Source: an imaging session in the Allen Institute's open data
# A still image does not fade from the inhibitory cells of visual cortex

Visual cortex is usually described as a detector of change: it answers a new image with a burst and then adapts. The inhibitory neurons of this mouse gave the burst, but they did not then fall quiet. Over the next few seconds they settled into a pattern of activity specific to the stripes on the screen, and they held it for as long as could be measured. Fifteen seconds after a motionless grating appeared, they still identified it on 52 of 53 occasions. The mouse, a beginner at its task, meanwhile let nine changes in ten go by.

The same cells carried slower signals too. Some climbed steadily with the time since the last change, most followed the animal's fidgeting, and a few dozen began to shift about two seconds before it licked.

## The circuit and the experiment

Inhibitory neurons in primary visual cortex divide their work by target. Parvalbumin (PV) cells inhibit the cell bodies of excitatory pyramidal neurons, and somatostatin (SST) cells inhibit their dendrites. VIP cells mainly inhibit SST cells, and so release pyramidal neurons from inhibition. Layer 1, just under the surface, has its own interneurons, which lie among long-range inputs from other areas. Here all these classes were targeted together with the calcium indicator jGCaMP8s. The recording cannot tell them apart, so every assignment of a cell type below is a guess.

A two-photon microscope followed a patch of cortex 400 µm wide at eight depths, from 54 µm (taken as layer 1) to 314 µm, about 11 times a second for an hour. It yielded 542 cells, counting those seen at two depths only once. Activity is given as the percentage change in fluorescence (ΔF/F), or in units of each cell's own standard deviation (SD).

The mouse, a four-month-old male, was in the first operant stage of a change-detection task (Garrett et al., 2020, eLife). A static grating stayed on the screen and switched by a quarter turn every 7 to 38 s, typically after 9 s, with no blank in between. Licking within a second of the switch earned water, and licking early postponed the switch. There were four gratings, at 0°, 90°, 180° and 270°. Gratings half a turn apart have the same orientation, and I call them twins.

Of 333 changes, 28 came with free water. The mouse caught 34 of the other 305, and licked at none of 68 sham changes, when the screen stayed the same. In the first 13 minutes it caught 24 of 58, about three times what its spontaneous licking would have earned, and afterwards only 10 of 247. Most of the hour therefore shows the circuit seeing changes without the animal acting on them.

## 1. The pattern for a grating appears quickly, gains cells over seconds and then stays

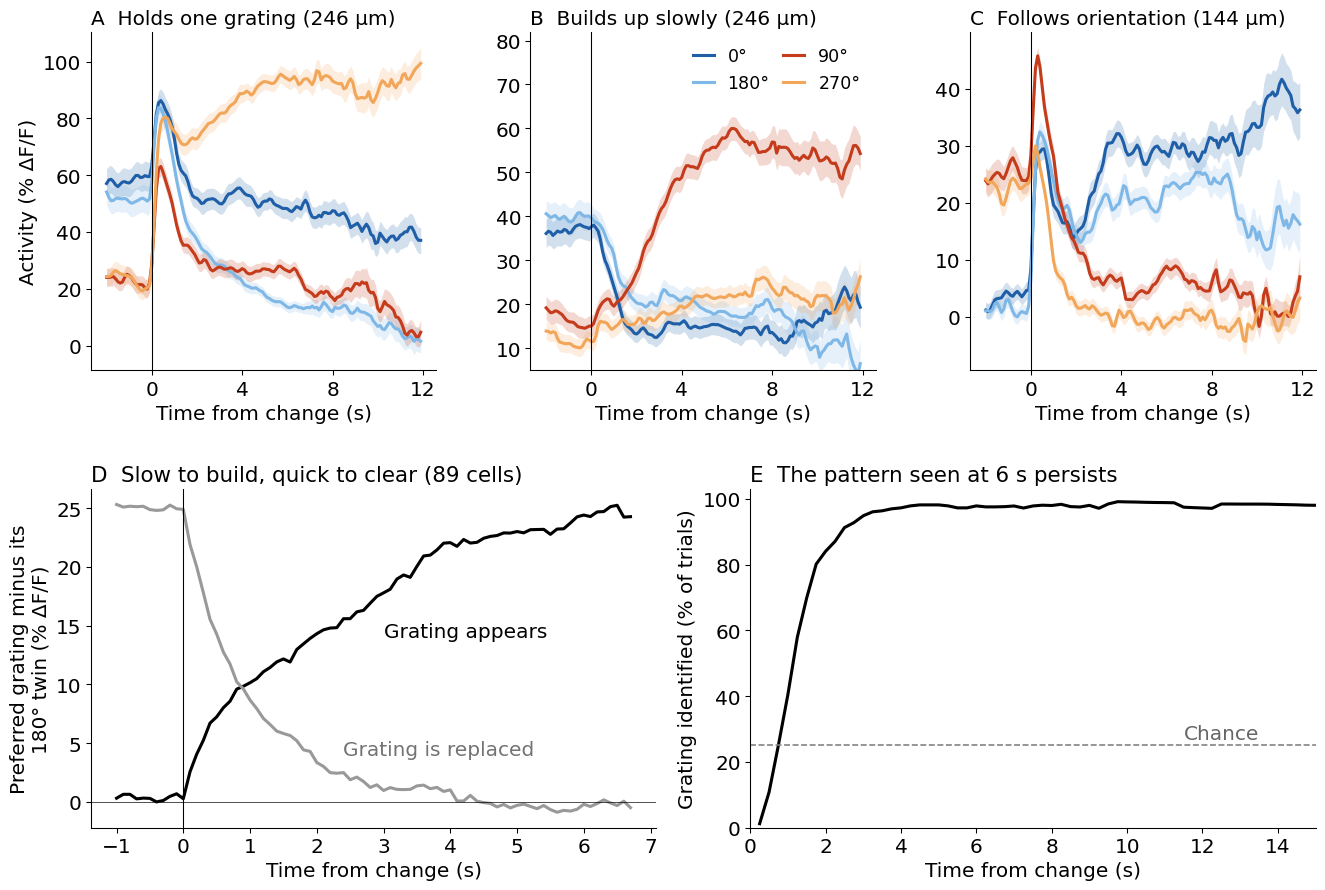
*A–C: three strongly selective cells, averaged by the grating that appeared at time zero. D: growth and loss of selectivity in fluorescence, which lags firing. E: how often the population pattern seen at 6 s identifies the grating on other trials. It starts below chance because the previous pattern is still clearing.*

Between 4 and 6.7 s after a change, 428 cells (79%) were more active for some gratings than for others. Most preferences were modest, accounting for a median of 9% of a cell's variation from trial to trial. In 77 cells the grating accounted for more than 20%. These strongly selective cells lay deep, making up 25% of the cells at 202–314 µm and 5% of those above. The difference remained among cells with clean signals.

Together the cells identified the grating on 98% of held-out trials at 6 s, where chance is 25%. They did as well on the 120 trials with no licking, no water and almost no movement.

In fluorescence, the pattern formed more slowly than it cleared. In 89 cells that clearly preferred one grating to its twin, the difference took 1.6 s to reach half its final size and 4 s to reach 90%. When the grating was replaced, the difference halved in 0.7 s. Forty of these cells reached the halfway point within a second, whereas 30 needed more than two. A sluggish indicator would slow the rise and the fall alike, so it is unlikely to be the whole explanation.

The indicator does exaggerate the build-up, however. With its decay allowed for, the opening burst was already between two-thirds and twice as selective as the held pattern, depending on the decay assumed. The 30 slow cells stayed slow, needing 1.8 s or more to reach half size. The population thus knows the grating almost at once, and some of its members join seconds later.

In other work, PV and VIP cells and some SST cells grew more responsive during ten seconds of a high-contrast drifting grating, while most SST cells weakened (Heintz et al., 2022, Nature Communications). The late joiners here may be a stimulus-specific form of that sensitization. They could receive steady, tuned excitation that emerges only as the inhibition set off by the change wears away. Small eye movements, which were not measured, could keep that excitation fresh.

## 2. The cells seem to care where the stripes fall

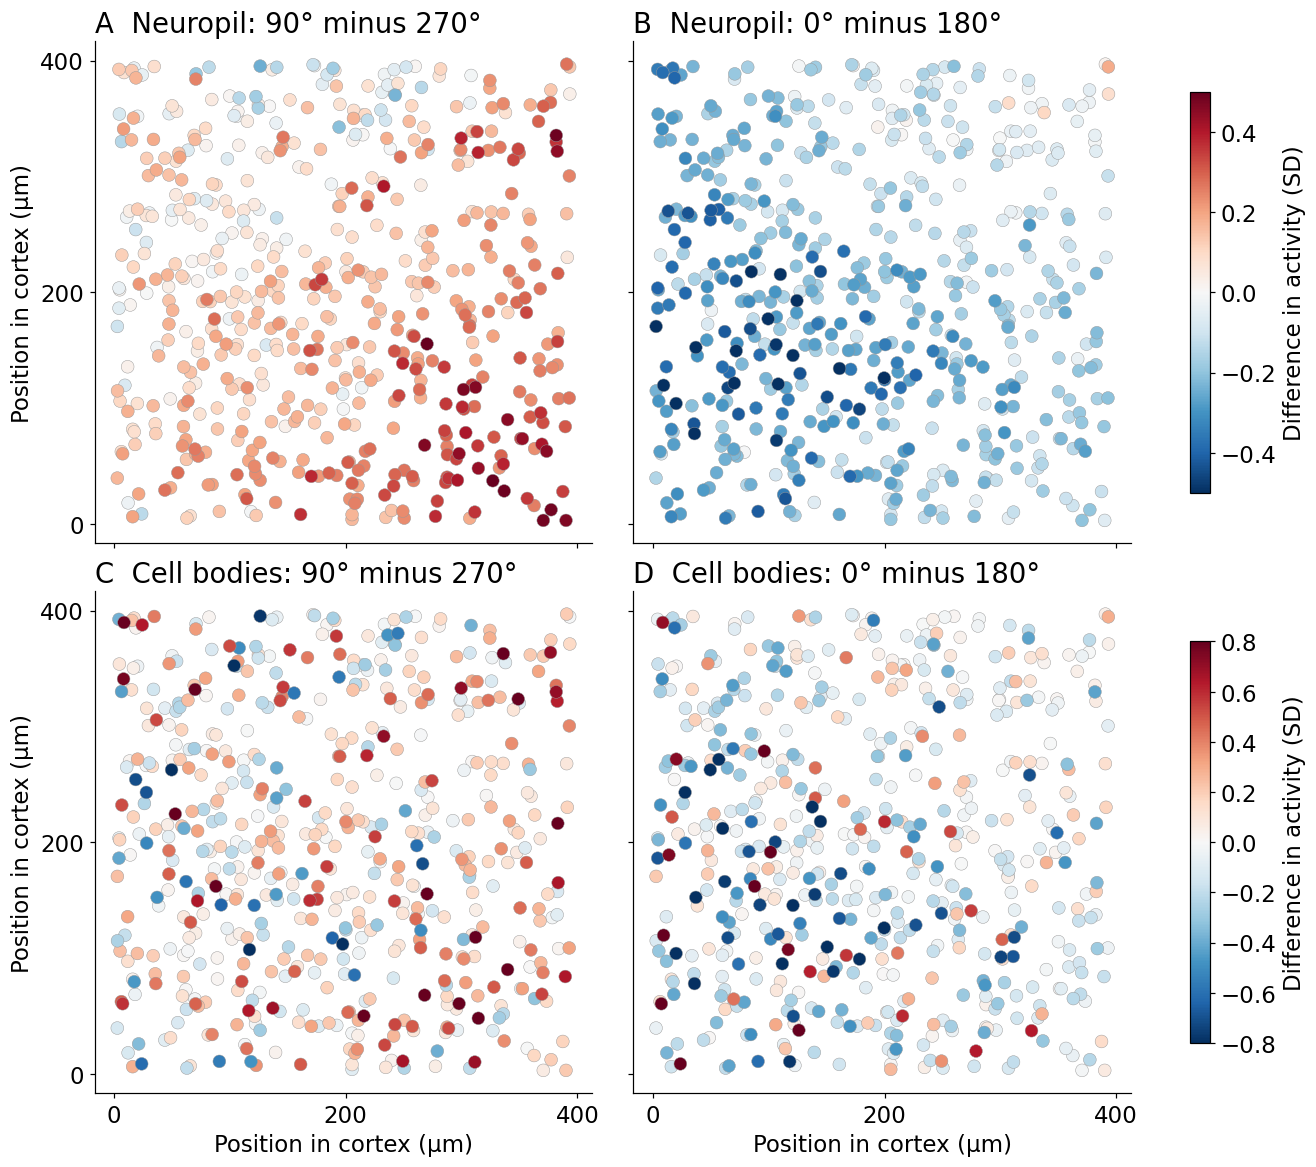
*Preference between twin gratings at 4–6.7 s, seen from above with all depths overlaid. Each dot is a cell body (bottom) or the neuropil around it (top, with stray light from the screen subtracted). Red favours the first grating named.*

A cell that signals only orientation should treat twins alike. Yet 337 cells (62%) distinguished at least one pair of twins, nearly as many as the 351 that distinguished the two orientations. Twins differed by 0.32–0.33 SD per cell, and gratings at right angles by 0.30–0.41 SD. For this population, half a turn made about as much difference as a quarter turn.

The likely reason is that half a turn moves the light and dark bars to different places. The twins were not identical on the screen, since a little more stray light reached the microscope at 0° than at 180°. That light amounted to only about 0.4% ΔF/F in a typical cell, and the cells were just as selective without it.

The neuropil, the mesh of inhibitory axons and dendrites between the cell bodies, also points to bar position. Its preference for 90° over 270° changed smoothly along one direction in the cortex, at all eight depths and in both halves of the session. It favoured 180° over 0° almost everywhere, with a weaker gradient running about 75° from the first. Two sets of perpendicular stripes could leave such a trace on the cortical map of visual space. That map was not measured, however, and the second gradient is uncertain because it fades into the shadow of a large blood vessel.

Cell bodies followed the gradients only loosely. Position accounted for a third to a half of the variation in neuropil preference and for 1–4% in cell bodies, and neighbours often preferred opposite twins. Their selectivity therefore cannot simply be light from the surrounding neuropil. Each cell probably draws on its own sample of inputs that prefer light or dark at particular places, and the map emerges in the average.

The population was also lopsided. Of the 428 selective cells, 211 preferred the 90° grating and only 41 preferred 0°. That may say more about which bars covered this small patch of visual space than about orientation tuning.

## 3. After a change, layer 1 stays up while the cells beneath it dip

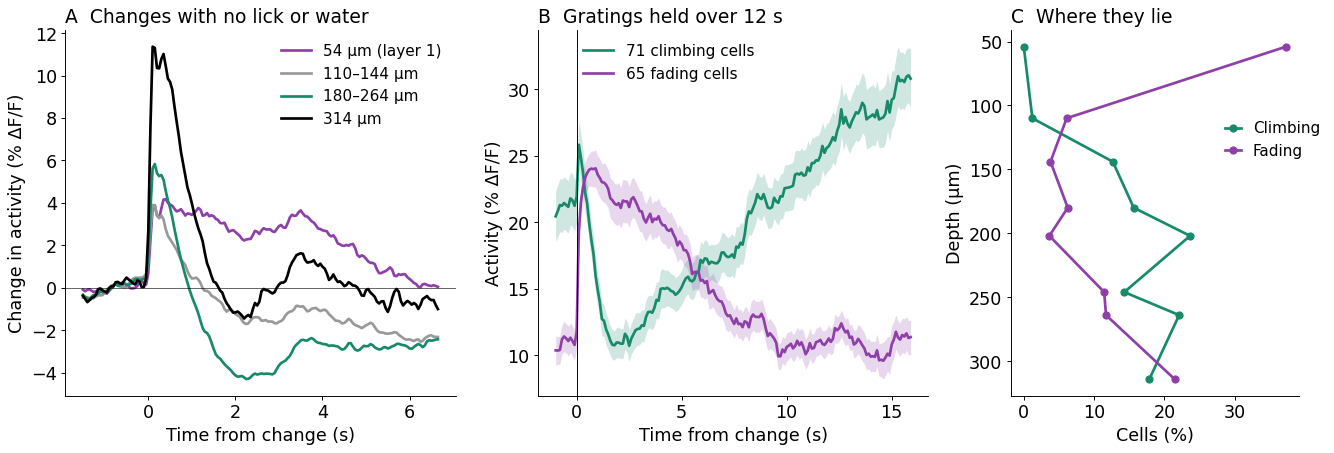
*A: average response by depth to 231 changes with no licking or water. B: cells that climb or fade while a grating stays on. C: their share of the cells at each depth.*

Each change drove a burst that began within about a tenth of a second. In the first half second 381 cells (70%) rose and 64 (12%) fell, whereas only one cell appeared to respond to sham changes. The burst averaged 3% ΔF/F at 110–180 µm and 11% at 314 µm. That fits feedforward drive arriving from the thalamus and layer 4, or a different mix of cell types at depth.

Then the depths parted. Between 1.5 and 3 s after changes with no lick or water, cells at 180–264 µm sank 3.9% below their earlier level, with 148 of 266 suppressed and only 21 elevated. Layer 1 cells stayed 2.7% above theirs, with 26 of 59 elevated and only 4 suppressed.

The layer 1 plateau depended on the animal's state. It was 4.9% when the mouse was restless and 0.7%, indistinguishable from zero, when it was still. The deeper dip occurred in both states. On rewarded trials the contrast vanished, and all depths rose by 5–8%.

In auditory cortex, layer 1 interneurons marked by the gene NDNF give prolonged inhibition to pyramidal dendrites (Abs et al., 2018, Neuron). If these are the same kind of cell, a change seen in an aroused state would be followed by several seconds in which inhibition shifts toward the dendritic tufts. Layer 1 is unlikely to be the sole cause of the dip beneath it, because the dip was deepest in the still mouse, when the plateau was absent.

## 4. Some cells track the time since the last change

On the 76 occasions when a grating stayed for more than 12 s, two opposite groups stood out. Seventy-one cells climbed from 11% ΔF/F at 2–3 s to 25% at 11–12 s, and showed no clear ceiling by 16 s. Sixty-five cells faded from 21% to 11%. Both trends recurred on the shorter trials, which played no part in choosing the cells.

The groups mingled at depth but parted near the surface. Layer 1 held 22 of the fading cells and no climbers, and all but one of the climbers lay at 144 µm or deeper.

As a group, the climbers rose under all four gratings, without licking and in a still mouse. A real change reset them, lowering their activity by 11 percentage points within three seconds. Through a sham change they kept rising.

In trained mice, VIP cells ramp up between familiar images and are suppressed when the next one appears (Garrett et al., 2020). It is tempting to call such ramps expectation. The climb continued after this mouse had largely stopped responding, however, and a simpler account would do: new contrast suppresses these cells, and the suppression slowly wears off. VIP cells are known to be suppressed by high-contrast drifting gratings (Millman et al., 2020, eLife). In keeping with this, the climbers jumped from 17% to 45% when the gratings ended. That single event is only a hint, because many other cells rose too and the climbers did not stand out before the first grating appeared.

## 5. Fidgeting moves the population more than the gratings do

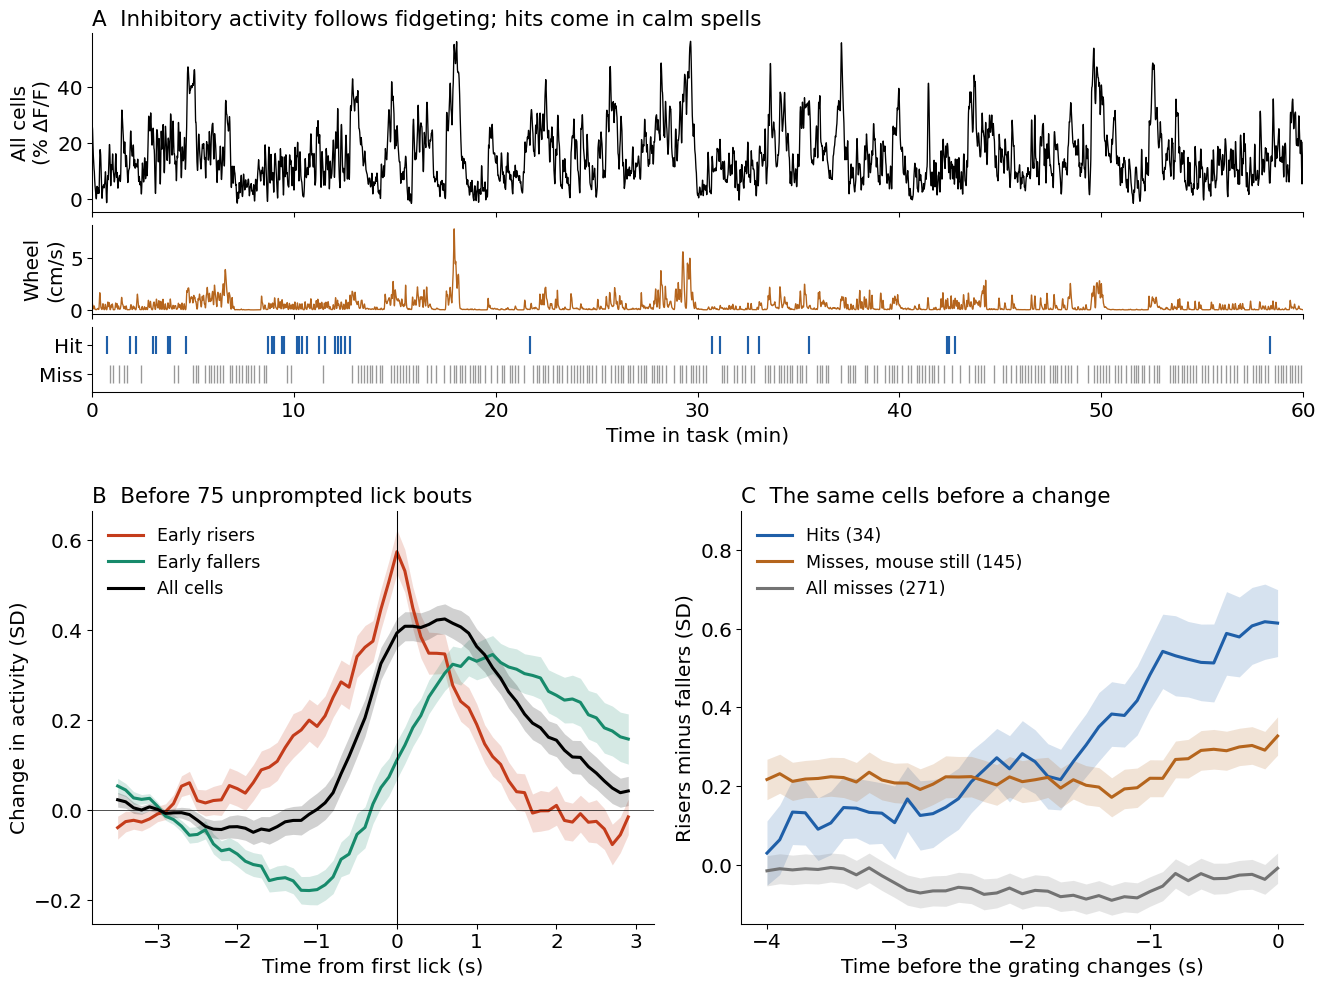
*A: average activity, wheel movement and performance over the hour. B: activity before licks that no change had prompted, relative to 3 s before the lick, on bouts not used to choose the cells. C: the balance of the two groups before hits and misses.*

This mouse hardly ran, exceeding 5 cm/s for only 0.3% of the session. Mostly it sat still or rocked the wheel back and forth. Even so, 483 cells (89%) became more active with movement and only 12 became less so. Average activity was 10% ΔF/F in stillness, 25% during fidgeting and 35% during slow walking. The step from stillness to fidgeting was three times the average burst evoked by a change. A session like this one could easily be classed as stationary throughout, and its largest signal overlooked.

Movement added to activity without enlarging the burst, which in responsive cells was 6.8% in stillness and 7.2% in motion. Arousal and locomotion are known to act on interneurons in ways that depend on subtype and stimulus (Dipoppa et al., 2018, Neuron; Bugeon et al., 2022, Nature). A shared arousal input probably explains the broad rise here, although brain motion may contribute.

The active state was the worse one for the task. The mouse caught 31 of 176 changes that found it still, and 3 of 129 that found it moving. Its misses were not failures of this circuit to see. Within 0.75 s the cells identified the new grating on 93% of misses and 94% of hits, where knowing the outgoing grating would give only 50%. The burst was larger on hits, 7.1% against 4.5% in the first quarter second, well before the typical lick at 0.61 s. That extra activity could reflect attention or the start of the movement.

## 6. A small group shifts two seconds before the mouse acts

The mouse began 75 bouts of licking at least 4 s after any change, water or earlier lick. In the last half second before the tongue reached the spout, 374 cells rose, at about the time the wheel typically began to move.

A smaller group moved much earlier. Between 1.5 and 0.7 s before the lick, while the population average was still flat, 28 cells were already rising and 33 were falling. Twelve of the early risers lay at the deepest level, which held only a tenth of all cells. On held-out bouts, the risers began to climb about 2 s before the lick, when the fallers had already been sinking for seconds. The separation appeared in 63 of the 75 bouts, and it persisted when the wheel was still.

The signal was not specific to licking. It also preceded wheel twitches with no lick, at about two-thirds the size. Part of it is probably recovery from the previous action, since about 40% of the separation appeared after similar recent behaviour even when no lick followed. In the 23 bouts that followed ten seconds without a lick, the fall disappeared, while the risers rose as usual.

The same balance foretold the response to a change that had not yet happened. When it stood in its top third during the preceding second, the mouse caught 22 of 102 changes. In the bottom third it caught none of 102. Much of this reflects stillness. The cells ranked a hit above a miss 77% of the time, but the wheel alone managed 72%. The fallers carried the prediction, scoring 76% on their own against 61% for the risers. Among still trials from the same five-minute stretch, the balance managed about 64%, only marginally above chance (p = 0.02–0.10, depending on what counts as still).

My guess is that the early risers receive a growing readiness to move, from frontal cortex or from neuromodulatory axons, and that the fallers mark a mouse that has settled enough to respond. Unmeasured movements of the face or eyes could also produce the early signal.

## 7. The response outlasts the mouse's interest, and almost no recorded cell stays out

The mouse largely gave up after 13 minutes, but the cells did not habituate. On changes without licks or water, the burst in responsive cells was 6.4%, 6.5% and 7.8% in successive thirds of the hour, with no reliable trend. The held patterns from the first third identified 97% of the gratings in the last third.

Nor did the wait between changes clearly matter. The burst was about one percentage point larger after waits of over 12 s than after waits of under 8 s, a difference within chance. Seven seconds is probably long enough for the inputs that drive it to recover.

Ninety-seven cells showed no consistent rise or fall at the moment of change, and an experiment with brief flashes might have called them unresponsive. Yet 65 of them distinguished the gratings seconds later. Only 12 cells (2%) showed no onset response, no delayed response and no preference. Their signals were no noisier than the rest, and eight of them followed movement. Wholly silent cells may have escaped detection.

## What this adds up to

In this one mouse, inhibition during steady viewing was far from a uniform brake. It reported that the scene had changed, which grating was showing, roughly how long it had been there and whether the animal was moving or about to move. The visual signals were present with or without a response, and the mouse detected changes while it was engaged, so its misses probably arose downstream, in motivation or in linking a change to a lick. One session cannot show which of these features training will alter, or which classes of interneuron carry them.

